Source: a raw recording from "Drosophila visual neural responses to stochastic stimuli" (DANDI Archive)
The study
The authors image neurons of the motion-detection circuit in the optic lobe of living Drosophila by two-photon microscopy while the flies view visual stimuli. They alter ion channel expression in single cell types to ask how the timing of excitatory and inhibitory inputs sets the speed tuning of the direction-selective T4 and T5 cells.

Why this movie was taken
It is one of many recordings, made to measure the responses of individual cell types with and without manipulation. This is a female control fly, no manipulation listed (Mi1_GC6f). Mi1 neurons, excitatory medulla inputs to T4, express GCaMP6f (brighter when calcium rises; 930 nm excitation). One fluorescence panel; no structures are labelled. The clip is an excerpt, raw frames 317-1096 of 10105, with 4 averaged per displayed frame (about 0.31 s apart, 0-59.69 s, assuming 13 Hz; the series header says 3 Hz, taken to be an error). Averaging can hide fast changes. Slight smoothing, fixed contrast, no bleaching correction; stored frames appear already motion-corrected, so black margins and jumps can occur. The stimulus during this clip is not stored; horizontal stripes or uniform background flicker are probably stray stimulus light. Scale not recorded; orientation may be rotated or mirrored.

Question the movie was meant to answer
Does GCaMP6f fluorescence in Mi1 neurons of a control fly change over time during a visual-stimulus session, and if so where and how?

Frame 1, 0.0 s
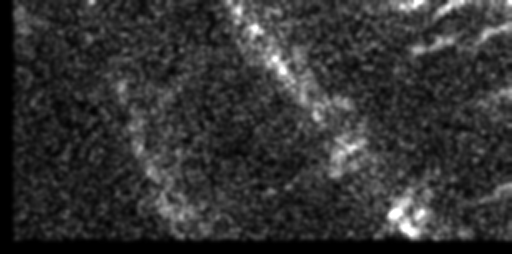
Mi1 neurons are columnar cells of the medulla, roughly one per point in visual space, so neighbouring cells together carry a map of the fly's view. Known anatomy places their cell bodies in the outer medulla rind, dendrites in layers M1 and M5 and axon terminals in M9/10 [PMC5991427]. Light hyperpolarises the photoreceptor target L1, which releases less glutamate. Because glutamate inhibits Mi1, less of it lets Mi1 depolarise, so the cell responds to brightening. In M10, cholinergic Mi1 terminals excite T4 dendrites, where their timing relative to other inputs helps create direction selectivity. GCaMP6f reports the calcium that follows this depolarisation, as a slower proxy for voltage. This control recording asks what Mi1 does with its normal channels, as a baseline for altered cells.

At this moment the labelled neurites form an oblique, beaded band, continuing into brighter clumps at its lower end, and a fainter curved band across a dim gap. This arrangement fits arbors stacked in separate medulla layers, though I can't assign layer numbers. The thin streaks to one side could be neurites leading toward cell bodies or fibres running to a further arbor layer outside the field. Bright beads could be varicosities with higher calcium or simply denser, better-focused membrane with more indicator; one frame cannot separate these, so activity is undetermined.

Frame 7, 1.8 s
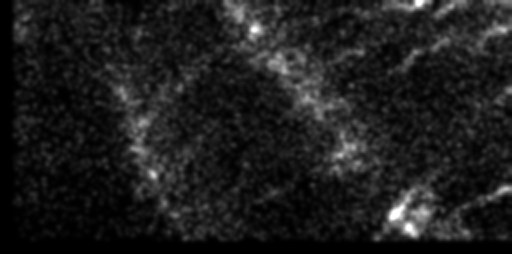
The Mi1 arbors show no clear, sustained calcium response over these 1.8 s. Beads in the oblique band fade, partly return at about 1.5 s and weaken again, while the curved band dims and blurs over the first second before its beads reappear. Those changes are close to the frame-to-frame flicker and do not sweep across neighbouring columns as a moving edge might make them do. Small calcium fluctuations are possible, but the thin neurites also change in visible length and shape, and a new stretch appears beside the oblique band. Neurites do not regrow this fast, so slight movement of the brain through the focal plane probably explains much of this.

At 1.8 s the background falls across the field, probably less stray stimulus light, yet both bands remain. Their glow therefore comes largely from GCaMP6f in the cells. If the screen did darken, Mi1 calcium would be expected to fall, with some delay, but no clear fall is visible yet.

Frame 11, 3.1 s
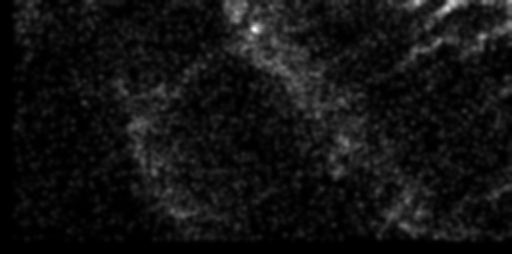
The Mi1 arbors lose fluorescence over 1.3 s, most strongly in the clump at the lower end of the oblique band. Above the local background, the clump falls by nearly three quarters between 1.8 and 3.1 s, with a time constant of about 0.6 s. The arbor next to it halves and the curved band also weakens, but the beads at the other end of the oblique band change little.

A calcium fall is the better explanation, because the background drops to about a third of its level just as the clump begins to fade. If that drop marks the screen darkening, L1 releases more glutamate, Mi1 repolarises, and pumps and exchangers clear calcium while GCaMP6f releases its own more slowly. A decline over about a second suits that sequence. The weak change in the upper beads means that not every column or depth reports the step equally.

Tissue movement remains a rival. The clump changes shape as it fades, and the thin neurite beside it fades too, while one upper bead dims and is bright again at 3.1 s. Focus therefore may alter the size of the loss, although it need not have caused it.

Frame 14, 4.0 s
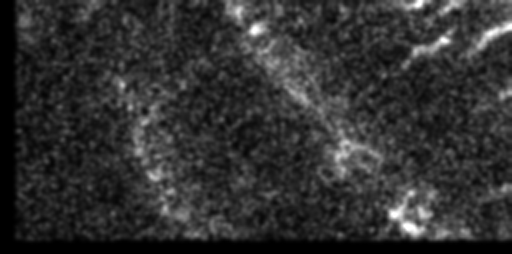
The Mi1 arbors regain the fluorescence they had lost, so the earlier fade was reversible and not bleaching or damage. The arbor above the lower clump partly recovers by 3.4 s, before the background changes, so focus or a local input must explain that part. The clump stays faint until 3.4 s, edges up at 3.7 s as the background begins to rise, and at 4.0 s more than doubles. The curved band gains much less, mainly toward its lower end.

The background in the unlabelled gap jumps at 4.0 s, probably from stray stimulus light. That adds to every structure, but the clump rises well beyond it, so its own GCaMP6f signal must have grown. An ON response is now the better reading: with the screen bright again, L1 would release less glutamate and Mi1 would depolarise, letting calcium in, and GCaMP6f could report this within one displayed frame.

Focus still contributes. Fine loops of neurite stand out around dark, unlabelled spaces, and the thin side neurites sharpen and brighten too.

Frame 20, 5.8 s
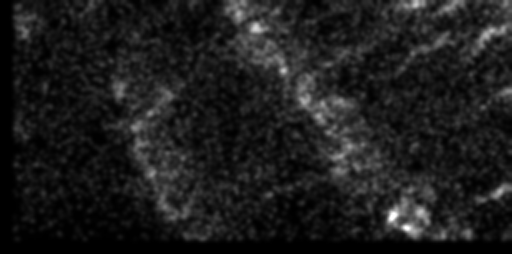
The Mi1 arbors dip soon after the light step and then partly recover while the background stays high. Beyond the background, the lower clump falls about 15% by 4.3–4.6 s and slightly exceeds its 4.0 s level by 5.2 s. The neighbouring arbor falls about 40% by 4.9 s and regains most of it by 5.5 s, with the rest of the oblique band following a similar course. The same dip and return occurred in the first bright phase, between 0.6 and 1.5 s, so it could belong to the ON response: an initial transient, brief relaxation through feedback or adaptation, then a sustained level. In other work Mi1 calcium rises transiently to a light step and settles on a plateau within 2 s [PMC6845231]; a rebound is not part of that description.

Focus may also contribute, because the neighbouring arbor's loops blur into a diffuse patch and return in a different shape, which calcium would not do.

At 5.8 s the background falls again, yet the middle of the oblique band and the forked outline of the curved band stand out, partly from better contrast against less stray light. If this fall means darkening, Mi1 calcium should decline over the next second, as the clump's fluorescence did after 1.8 s.

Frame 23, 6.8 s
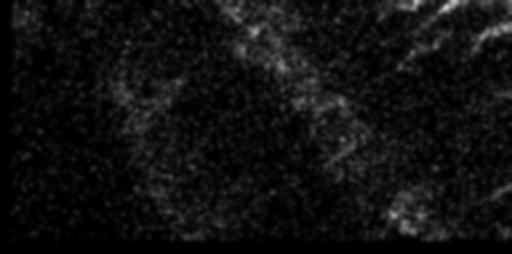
The Mi1 arbors lose fluorescence again after the background falls, as a stimulus-linked calcium decline would predict. The lower clump dims from 5.8 to 6.8 s, and the middle of the oblique band and the curved band weaken mainly by 6.2–6.5 s. Background drops further by 6.2 s, so lost stray light accounts for part of this, but the clump falls far more than the unlabelled gap. With background changes near 1.8, 4.0 and 5.8 s, the screen may be alternating about every 2 s, with Mi1 depolarising in the bright phase and repolarising in the dark.

Focus still confounds the size of the fall. The clump changes from a ring to a slanted rod and then diffuse spots, while a thin neurite appears mid-band at 6.8 s. The side neurites near the upper end stay bright, which fits either a tilted focal plane or weaker calcium changes in fibres than in synaptic arbors. Recovery near 8 s would strengthen the stimulus reading.

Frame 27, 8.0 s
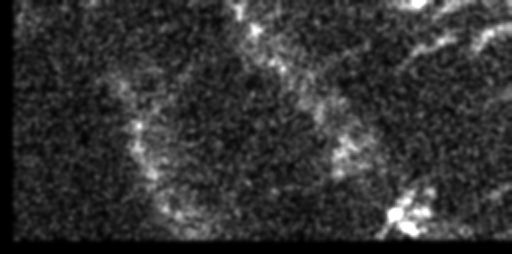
The Mi1 arbors brighten together on schedule, the recovery expected if the screen alternates about every 2 s. Fluorescence stays low to 7.4 s. By 7.7 s the lower clump, the mid-band arbor and the curved band begin to rise as the background lifts, and all jump at 8.0 s, the clump most. Stray light adds to everything, but these arbors gain far more than the unlabelled gap. The rise comes about 4 s after the last one, as the two falls were also about 4 s apart, so a repeating ON response is now the better reading: less glutamate from L1 probably lets Mi1 depolarise and calcium enter its arbors.

The curved band joins in more clearly than at 4.0 s, so the response probably spans more than one layer. Focus still contributes: the lowest side neurite fades as the arbors brighten, while other fibres stay bright or brighten. The size of the calcium rise, and each arbor's share, remain uncertain.

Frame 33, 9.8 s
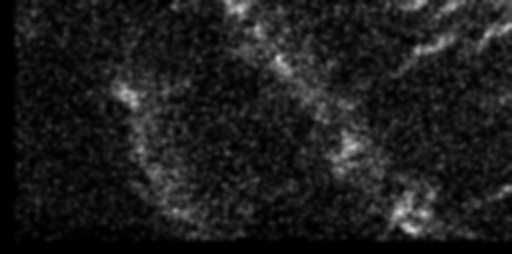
The Mi1 arbors lose the 8.0 s peak while the background stays high, so their calcium probably relaxes partway while the light is still on. Above the background, the lower clump falls by almost half from 8.0 to 8.9 s, then partly rebounds by 9.2–9.5 s. Mi1 is known from other work to give a transient calcium rise at light onset that decays to a plateau within 2 s [PMC6845231], so this fits adaptation after an ON response. The decay is largest here, but a dip about 0.3–0.9 s into the light followed by a rebound also occurred in the two earlier bright phases.

The arbors also fall partly out of step. The arbor above the clump dips at 8.3 s and recovers by 8.9 s, whereas the curved band stays weak until 9.2 s and brightens at 9.5–9.8 s. One shared light step would not readily produce this; focus drift or local stimuli could. The background falls at 9.8 s, about 1.8 s after it rose, supporting the alternation. The curved band's upper end brightens against that fall, so its GCaMP6f signal has grown, though perhaps through focus.

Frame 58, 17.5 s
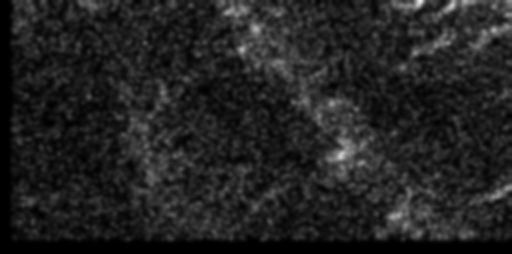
The Mi1 arbors respond once more to a light step, and then the stimulus changes. In the dark phase the lower clump fades again by 10.8 s, the third such fall, while the curved band's upper end is brightest at 11.4 s, so it does not follow the light. At 12.0 s the background rises as the 4 s rhythm predicts, but only to about midway between the earlier bright and dark levels. The lower clump and the arbor above it jump with it, peak at 12.0–12.3 s and decline over the next second or so. A smaller light step giving a transient ON response explains this well.

The background then stays near that middle level instead of darkening at about 13.8 s, and fine horizontal stripes strengthen. The simple 2 s alternation has ended, probably giving way to a mid-grey screen or to light that varies faster than one displayed frame.

Between 15.4 and 16.9 s both bands and the side neurites brighten together, and the curved band's beads stand out, without a comparable light step. This rise is therefore not a fourth flash response; drift into focus or a response to the new stimulus could cause it. The background dips at 17.2 s, the clump fades with it, and it remains dim at 17.5 s.

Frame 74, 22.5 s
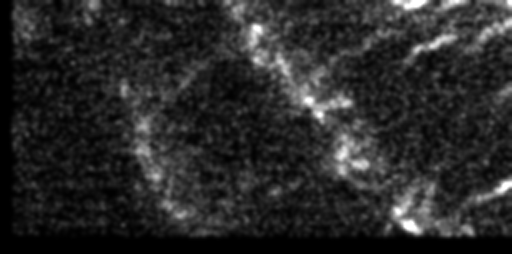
The Mi1 arbors brighten together at 22.2–22.5 s, just as the background changes character. From 17.2 to 21.8 s the background lurches up and down from one displayed frame to the next, and the arbors stay fairly dim with only small rises. By 22.2 s it has settled near an intermediate level with fine stripes, and within about half a second the middle of the oblique band has roughly tripled above background, while the lower clump and the curved band nearly double.

The unlabelled gap brightens only modestly, so stray light can't explain gains this large. Calcium entry driven by the changed stimulus is plausible, whether through brighter mean light or faster variation that Mi1 sums. Yet beads and a short side branch become crisp and the side neurites brighten strongly too, so the tissue may also have moved into focus.

A thin fibre is visible from 20.9 s, running from the oblique band across the gap toward the curved band. Probably it is a Mi1 axon linking arbors in successive layers, supporting the view that both bands belong to the same columnar cells.

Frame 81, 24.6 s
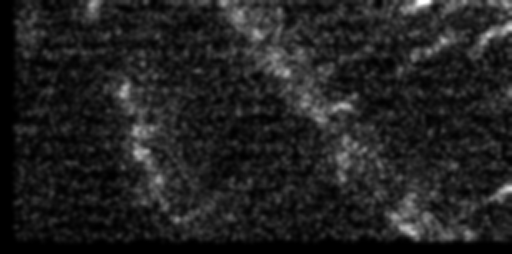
The Mi1 arbors in the oblique band lose their 22.5 s peak over about two seconds, which fits calcium being cleared after a transient ON response. The lower clump stays bright at 22.8 s, then fades from 23.1 s. The mid-band beads and side branch hold until about 23.4 s, weaken by 24.0 s, partly return at 24.3 s and are dimmest at 24.6 s. GCaMP6f releases calcium within a fraction of a second in other work, so a fall this slow would need a lingering input, slow clearance or drift.

The curved band doesn't follow: its beads sharpen at 24.3 s, and its upper end stays distinct at 24.6 s. If both bands belong to the same columnar cells, a shared depolarisation should not readily leave them moving oppositely, although local calcium handling could differ. The fibre crossing the gap also disappears by about 23.4 s, too fast for retraction. Focal drift therefore probably contributes, favouring one layer as the other blurs.

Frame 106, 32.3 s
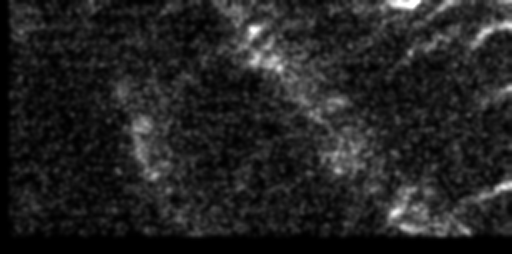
The Mi1 arbors stay raised while the background is steady, collapse when it starts lurching, and recover when it settles. From 24.6 s the middle and upper parts of the oblique band brighten strongly by 25.8 s and stay high at 27.1 s, although the lower clump does not join that rise. The background then plunges at 27.4–27.7 s, and the arbors lose about half their signal within the same 0.6 s. They stay low to 31.7 s as the background jumps between bright and dark. By 32.3 s the background has steadied and the lower clump, a bead in the upper band and the curved band have recovered, while the mid-band branch stays blurred.

The low state lasts through individual bright frames, so lost stray light can't explain it. Less effective light would leave L1 releasing more glutamate and Mi1 calcium lower. However, the side neurites also fade, so movement of the brain timed to the stimulus remains possible.

At 25.8–27.1 s a thin fibre links the side neurites to the mid-band, so these belong to the same cells, either as cell-body neurites or as fibres to a more superficial arbor. In either case the oblique band is probably the more superficial layer, with the curved band deeper. A faint fibre across the gap reappears too, confirming that its earlier disappearance wasn't retraction.

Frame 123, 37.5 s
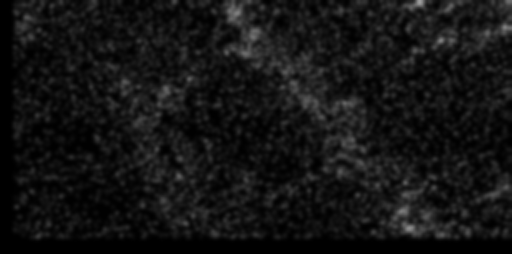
The Mi1 arbors brighten together and then decline in two phases, probably through both calcium and movement. By 33.2 s the oblique band's beads and side branch sharpen, the curved band's outline emerges and a fibre joins the two across the gap. This is the clearest view yet of that fibre, strengthening the idea that the layers share Mi1 axons. The background meanwhile is steady and finely striped, as it was during the raised period from 22.2 to 27.1 s. Two such periods, about 10 s apart, suggest that the arbors follow a repeating stimulus block.

The oblique band stays high at 34.2 s, when the curved band is already weaker, then fades to 36.6 s under nearly constant background. Slow adaptation could do this, but the motion-correction margin widens by 35.7 s and narrows again by 37.2 s, so the brain was moving sideways and perhaps in depth.

By 37.5 s both bands, the lower clump and the side neurites have dropped sharply, and the gap has lost about 40% of its brightness since 36.6 s. Darkening could therefore repolarise Mi1 while also removing stray light, although the fibres' equally strong loss means that added defocus is likely too.

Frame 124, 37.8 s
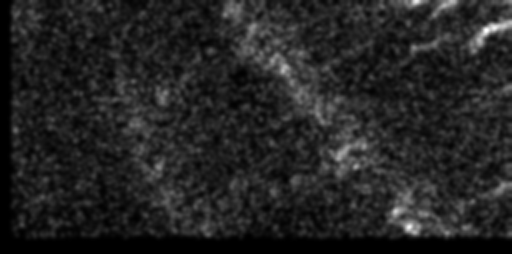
The Mi1 arbors rebound within one displayed frame as the background doubles, and one side neurite rebounds much more. Above the local background the arbor over the clump doubles, the lower clump and the upper band gain nearly as much, and the curved band rises by about half. The thickest side neurite more than triples and becomes one of the sharpest structures in view, while the neighbouring fibre and the lowest one remain faint and broken and gain only about as much as the arbors.

Calcium entry can brighten a fibre this fast but would not sharpen just one of several neighbours so strongly, so part of the tissue has probably moved back into focus. This supports the view that defocus caused some of the 37.5 s drop.

An ON response is probably superimposed. The unlabelled gap brightens, probably from stray stimulus light, but the arbors' gains exceed it. If this is light onset, less glutamate from L1 should let Mi1 depolarise, and arbor calcium should keep climbing over the next few hundred milliseconds without further sharpening of the fibres.

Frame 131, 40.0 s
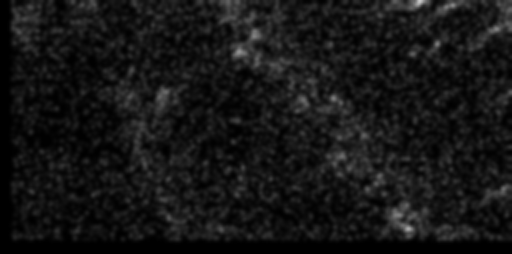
The Mi1 arbors don't show the sustained calcium climb expected after a light onset. At 38.2 s the lower clump dims, the neighbouring arbor's loop dissolves into a diffuse patch and neither the mid-band nor the curved band gains, although the background stays high, so any ON response was brief. The clump partly recovers at 38.5 s, then most arbors fade to a low at 39.4 s.

That low is not a response to darkness in the same frame: the background dips at 38.8 s but is bright again at 39.4 s, when the arbors are weakest. The side neurites also nearly vanish at 39.4 s and partly return by 39.7 s, so it is probably largely defocus, although calcium lagging the earlier dip could contribute. When those fibres return, the arbor above the clump stays well below its 37.8–38.2 s level, and it remains weak at 40.0 s. A real calcium fall could underlie this: the gap has darkened again, and if the screen did too, more glutamate from L1 would repolarise Mi1. The curved band's faint outline persists at 40.0 s, again arguing against one uniform change across layers.

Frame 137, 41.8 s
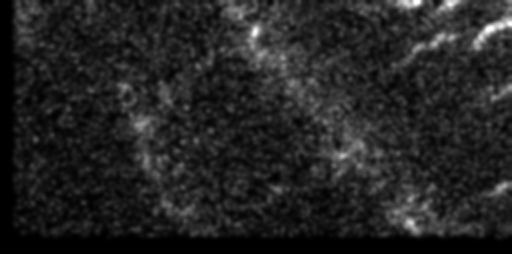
The Mi1 arbors in the oblique band show a brief rise that may be a small ON response, but the fibres beside them mainly report movement through focus. At 40.3 s those fibres nearly vanish and the arbors are weak. Background, including the unlabelled gap, lifts by 40.6 s, and by 40.9 s the arbor above the clump and the clump itself brighten beyond it as the fibres become continuous. By 41.2 s these arbors have partly dimmed while the main fibre stays sharp. That separation fits calcium entering and clearing in the arbors better than pure defocus, although the background falls too, so less stray light contributes.

The later change looks different. At 41.8 s the fibres are at their brightest and the curved band's beads emerge, and the upper beads of the oblique band also rise clearly above their 40.9 s level. The mid-band and the arbor above the clump do not. The background has lifted again, so light may contribute, but a shared step should reach these arbors together; a shift in the tilted focal plane or a local input is the likelier cause.

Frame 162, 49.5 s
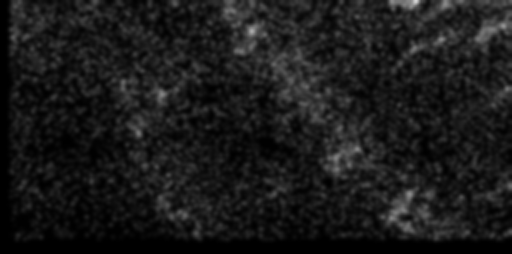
The Mi1 arbors rise together soon after the background steadies, then peak at different times and finally fade as a group. The background stops its large swings at about 42.2 s, and by 42.8 s the upper oblique band, the arbor above the clump, the mid-band, the curved band and the main side fibre have all brightened. The unlabelled gap hardly changes, so stray light can't explain this. It repeats, more weakly, the rises at 22.2 and 32.0–32.3 s, again about 10 s apart, which favours a response to a recurring stimulus block, although movement timed to that block could mimic one.

The upper band stays high at 43.1 s, the mid-band and its side branch peak at 44.3 s, and the lower clump at 45.5 s. Neighbouring columns view neighbouring points in space, so a moving edge could produce a sequence, but the arbor above the clump had already peaked at 42.8 s and the brain shifted sideways between 44.0 and 45.8 s. A rocking, tilted focal plane is therefore likelier.

From about 47 s the background swings again and the arbors stay low; by 49.5 s the mid-band is a diffuse patch and the side fibres have faded too. Less effective light and defocus probably share in this.

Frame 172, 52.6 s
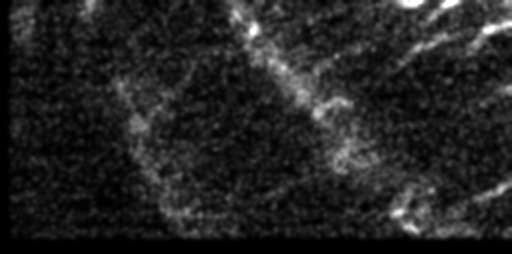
The Mi1 arbors brighten twice, first briefly with a swing in the background and then more strongly as it steadies. By 50.2 s the upper oblique band, the lower clump and the curved band all gain while remaining diffuse, which fits a modest ON response better than refocusing alone. However, the background lifts and the side fibres brighten too, so stray light and focus contribute. Most of that gain is gone by 51.7 s, when the background is dark. Calcium clearance may explain part of the decline, but the fading fibres suggest some defocus as well.

Between 52.0 and 52.6 s both layers rise sharply, and the mid-band roughly triples above a gap that brightens only modestly. The background has just settled to a steady, finely striped level, and this is the fourth such rise at intervals of about 10 s, after 22.2, 32.0–32.3 and 42.2–42.8 s. A calcium response to the recurring block is therefore the better reading. Still, the hooked side branch and fibres on both sides of the oblique band become crisp, so movement toward focus, perhaps itself timed to the stimulus, may add to it. The branch reappears where it was before, showing stable anatomy rather than regrowth.

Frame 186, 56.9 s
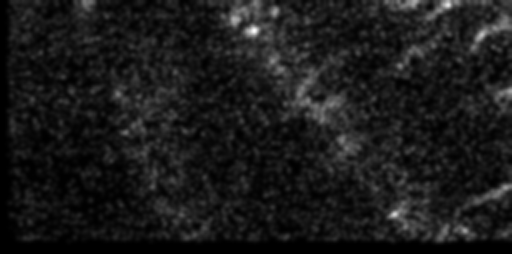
The Mi1 arbors stay raised while the background remains steady, then drop as it starts to darken. The middle of the oblique band peaks at 52.9 s, dims gradually to about 55.1 s and partly recovers at 55.7–56.0 s, so calcium or focus wavers without returning to the earlier low level. The beads at the band's upper end are strongest at 54.2–54.8 s. Those beads could carry a later, local calcium rise from neighbouring columns, but the main one is weak at 56.3 s, stronger at 56.6 s and weaker again at 56.9 s. Such reversals, with the mid-band's changing outline, fit a wavering focal plane at least as well.

From 56.3 to 56.9 s the mid-band, the curved band and the lower clump fall together, and the gap darkens by about a fifth. Repolarisation and calcium clearance after less light are plausible; lost stray light contributes, and the lowest side fibre changes little, so general defocus is not required. The clump keeps one bright spot.

A fibre from the side neurites repeatedly meets the mid-band at the same fork, and is still traceable at 56.9 s. This supports its identity as a neurite feeding that arbor.

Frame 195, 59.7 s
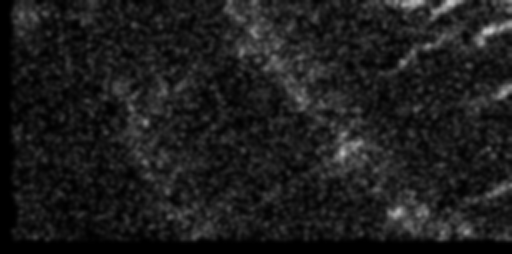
The Mi1 arbors show no strong shared calcium response here. The background is swinging again and the arbors stay near the low level seen in earlier periods of this kind. At 57.8 s the curved band, the lower clump and the arbor just above it gain modestly as the background rises, so a small ON response is possible. Stray light and focus contribute, because the side fibres sharpen too. Those fibres fade at 58.5–58.8 s while the background stays raised, which points to defocus.

By 59.7 s the fibres are crisp again and the arbor above the clump is bright and compact, yet the main upper bead has dispersed and the mid-band fork, last clear at 57.2 s, has not returned. The tissue has probably come back at a different depth or tilt, cutting through other parts of the same arbors.

Over the minute, Mi1 fluorescence followed the inferred stimulus at two scales: the lower clump rose and fell with the 2 s light steps up to 12 s, and most arbors were then higher in the steady, striped 5 s blocks from 22 s on than in the swinging ones between them. Without the stimulus record, calcium and stimulus-timed movement can't be fully separated.

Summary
Mi1 neurons carry brightening signals through the medulla to T4. From other work, light hyperpolarises L1, which releases less inhibitory glutamate, so Mi1 depolarises and calcium enters its arbors, where GCaMP6f reports it. Here two arbor bands, probably separate medulla layers, were joined at times by a thin fibre, clearest at 33.2 s. Side fibres led to cell bodies or to a further arbor layer.

Until 12 s the background alternated bright and dark every 2 s. The lower clump followed it, fading after 1.8, 5.8 and 9.8 s and rising at 4.0, 8.0 and 12.0 s, with a dip and partial rebound in each bright phase. From 12 s the background alternated between about 5 s of steady, finely striped light and 5 s of frame-to-frame swings. The arbors rose as the steady blocks began near 22, 32, 42 and 52 s, and dropped at or shortly before their ends near 27, 37, 47 and 57 s. Movement changed arbor outlines throughout, as in the near disappearance of fibres at 39.4 s. Nothing suggests growth, retraction or lasting damage.

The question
Yes, fluorescence changes over time, with different parts changing most in the two stimulus periods. Above background, the clump averaged about 2.3 times brighter in the light than in the dark, the arbor above it 1.8 times, and the upper band and curved band only about 1.1 times. The clump's falls had time constants of about 0.6–0.8 s. This repeated locking makes an ON calcium response the best reading for the first 12 s. Later, the steady blocks from 22 s exceeded the swinging ones about 2.4-fold in the mid-band, 1.8-fold in the curved band and 1.4-fold in the clump. Side fibres rose 1.4–2.1-fold too, so movement timed to the stimulus could share in this. Without the stimulus record, the calcium change's true size and cause stay uncertain.

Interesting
1. The light steps drive the clump most, while the later blocks raise the mid-band most. Columns viewing different parts of the screen could differ, or the focal plane could have shifted; low confidence. Mapping each column's receptive field with volumetric imaging would separate these.

2. In each 2 s light phase the clump dips within the first second and partly rebounds. This could reflect adaptation or feedback in Mi1's inputs; moderate-to-low confidence. Timed light steps of different lengths, with voltage and calcium imaging, could test it.

3. Here the arbors are brighter in steady than in swinging blocks, whereas another control and a fly expressing NaChBac in Mi1, with similar 10 s cycles, are brighter in the swinging blocks. Different stimuli, screen positions or movement could explain the reversal; low confidence. Stored stimulus timing and a calcium-insensitive red marker would settle it.

